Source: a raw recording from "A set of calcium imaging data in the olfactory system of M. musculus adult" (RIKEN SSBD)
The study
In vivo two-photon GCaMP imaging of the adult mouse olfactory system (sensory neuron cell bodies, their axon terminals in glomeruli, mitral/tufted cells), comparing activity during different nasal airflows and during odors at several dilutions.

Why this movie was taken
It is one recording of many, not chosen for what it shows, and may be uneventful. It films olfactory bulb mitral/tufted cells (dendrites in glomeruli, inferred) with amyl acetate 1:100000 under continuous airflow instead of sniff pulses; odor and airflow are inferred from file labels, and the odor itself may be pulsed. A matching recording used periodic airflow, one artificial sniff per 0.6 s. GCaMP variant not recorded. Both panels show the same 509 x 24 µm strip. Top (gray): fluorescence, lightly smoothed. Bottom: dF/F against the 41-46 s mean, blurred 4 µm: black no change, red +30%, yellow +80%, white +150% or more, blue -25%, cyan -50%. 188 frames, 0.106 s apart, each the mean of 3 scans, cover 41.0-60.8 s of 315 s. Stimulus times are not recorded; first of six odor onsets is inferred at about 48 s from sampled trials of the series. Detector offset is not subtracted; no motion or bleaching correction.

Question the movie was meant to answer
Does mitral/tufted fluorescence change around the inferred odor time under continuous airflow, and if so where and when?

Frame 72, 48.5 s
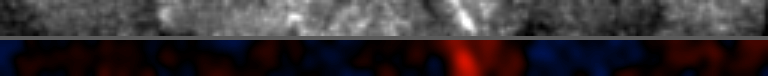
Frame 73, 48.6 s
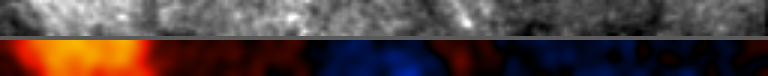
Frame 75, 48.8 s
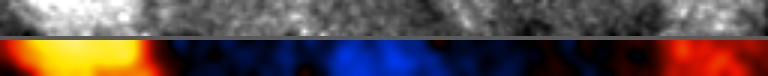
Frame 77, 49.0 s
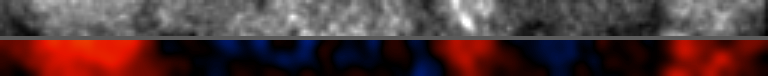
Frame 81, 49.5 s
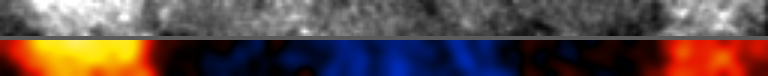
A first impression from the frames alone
The odor-time dip skips the nearest neighbor and begins in the same frame as the excitation. Seen: at 48.6 s the group touching the strong responder is flat or faintly raised, while the central half beyond it is already about 7% low. At 48.8 s that central half reaches about -17% within its usual borders, and the nearer group is only weakly low. Inference: if this is lateral inhibition it is target-specific rather than graded with distance. The simultaneous onset is also tight for inhibition triggered by the visible group followed by GCaMP decay, so the central cells may instead be inhibited or lose drive directly through other odor-activated glomeruli outside the strip. A floor effect matters: only zones with ongoing firing can show a large dip.

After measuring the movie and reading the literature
Odor quiets one glomerulus, spares a nearer one
In a living mouse, two of two odor onsets that excited one cluster of smell-relay fibers also quieted another cluster whose edge lies about 110 µm away, while the cluster between them carried on unchanged, so the quieting did not simply fade with distance; its cause is untested.

What could not be tested comes first: the cause. The clips show two odor onsets of one strip, three scans averaged per frame, with no blank-odor trial and no view of sensory input. The question that can be answered is whether odor-time dimming spreads outward from the excited glomerulus or picks a target.

The strip divides into six coherent zones with sharp borders, probably glomeruli. When odor arrives, the leftmost zone, G1, brightens strongly. By 48.8 s the third zone, G3, is down 17% on the movie's own color scale, while G2, lying between them, stays within its usual range. The step sits at the border of G2 and G3. The first reader's percentages are exact.

In this movie alone the evidence is moderate. G3 has spontaneous troughs of 23-30%, the first-burst dip is the deepest in the record, but the second-burst dip is ordinary and the whole-period mean is only z = -1.7. The periodic-airflow movie of the same strip is much clearer. G2, G3 and G4 brighten with each artificial sniff. In two of two odor cycles G3's transient shrinks, to 23 and 38 points from 66±10, with the mean at z = -7.6; G2 keeps 101 and 93 points against 93±6. Altogether G3 is lower than every comparison window in three of four bursts, and G2 is unremarkable or high in four of four. So the dimming is not graded with distance here, and in the periodic movie G2's sparing is no floor effect. G4 is mostly ordinary but low in one of four bursts. G5 is too weakly active to judge.

The reader's second point, simultaneous onset, is not established. In the main movie G3's level at 48.6 s is ordinary, and only the fall over two frames is rare. In the periodic movie G3 departs clearly about one frame after G1 and together with G6. Inhibition from G1 or G6 is therefore not excluded by timing, and an outside source is not required.

Two mechanisms remain about equally likely, by judgment. G3 may lose sensory drive: suppressed glomeruli usually lose glutamate input (PMC8059884). Or it may be inhibited through selective wiring: strong lateral inhibition was mapped to few, unorganized glomeruli regardless of distance up to 1 mm (PMC6367436).

Averaging limits timing but cannot create a dip confined to one zone. Selective suppression among glomeruli is known; what remains new is a compact example with an active, spared neighbor. The likely source paper could not be read, and its Figure 7 or S7 may already plot these traces.

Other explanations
1. Chance spontaneous trough. For: in the main movie G3 falls to -25% before odor and -30% at 50.5 s, the 12-frame mean is only z = -1.7, and the second burst is ordinary. Against: the first-burst trough is the deepest in the record; z = -7.6 and 2 of 2 cycles in the second movie. About 4% for the whole effect; much higher for the main movie's second dip.
2. Distance-graded inhibition masked in G2 by a floor or by G1's spilled light. For: spill raises the G2 bin nearest G1, and frames 75-76 of G2 are -9 to -10%. Against: bins farther in are flat up to the G3 border, and G2's large periodic transients are unchanged. About 3%.
3. Motion, focus, averaging or display artefact. Three-scan averaging limits timing and blurs onset but cannot create a dip confined to one zone; the excerpt limits it to one onset per clip. Sharp borders and opposite signs in neighboring zones argue against motion. About 1%.
4. The reader's timing argument, that inhibition by the visible group is too slow. Not supported: same-frame onset is not established, and G3's first-frame fall (16 points) is within its fastest spontaneous falls (19-31), so fluorescence decay does not exclude a G1 source.
5. G6 as source. Rises after the first fall of G3 in the main movie, but in the same frame as G3's clear departure in the periodic one; not excluded.

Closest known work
Nearest opened: PMC6367436: optogenetics with electrophysiology in mouse; strong lateral inhibition from a handful (about 5%) of unorganized glomeruli, rate independent of distance up to 1 mm. Same: selective, not graded. Differs: light instead of odor, single cells rather than imaged neighboring glomeruli. Left as new: only the odor-time, sniff-resolved example with an active spared neighbor.
PMC8059884 (opened): glutamate and calcium imaging of M/T glomeruli; suppression sparse, no surround, usually with loss of glutamate. Differs: a presynaptic measurement these movies lack.
PMC11908152 (opened): heterogeneous suppression in M/T glomeruli of awake mice, growing with excitation. Differs: no sniff-resolved neighbor comparison seen in the passages read.
PMC4801895 (opened): inhibitory maps inhomogeneous yet distance-dependent, partly contrary; cites Fantana 2008 for sparse, distance-independent inhibition.
PMC7335155 (opened): odor antagonism in sensory neurons; supports a peripheral rival, but in mixtures.
PMC13116878 (opened): airflow-driven basal activity differs between glomeruli.
PMC6474342 (not in the open collection): Economo 2016, 'Control of mitral/tufted cell output by selective inhibition among olfactory bulb glomeruli'; by title the closest, not read.
Inagaki 2020, Cell Rep (known from citations only): inhibition in sensory neurons.

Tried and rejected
- Same-frame onset: tested and not established. My earlier statement that both zones clearly depart at frame 74 in the periodic movie was too strong: G3 is clear at 75.
- G6 as source: I first rejected it; the periodic timing withdraws that. Its spontaneous peaks at 46.2, 53.8 and 55.0 s have no consistent G3 dip, but these were only three, picked by eye.
- Averaging six onsets and using single scans: not possible with the files given.
- Simple distance gradient: rejected by the 16 µm profile.
- Floor effect for G2: rejected in the periodic movie; for G5 it stands.
- G4: not wholly unaffected. Brief shortfall in the first periodic cycle (-2.6 sd at frame 75), low in the main second burst, otherwise ordinary; too weak to count as suppression or to exclude it.

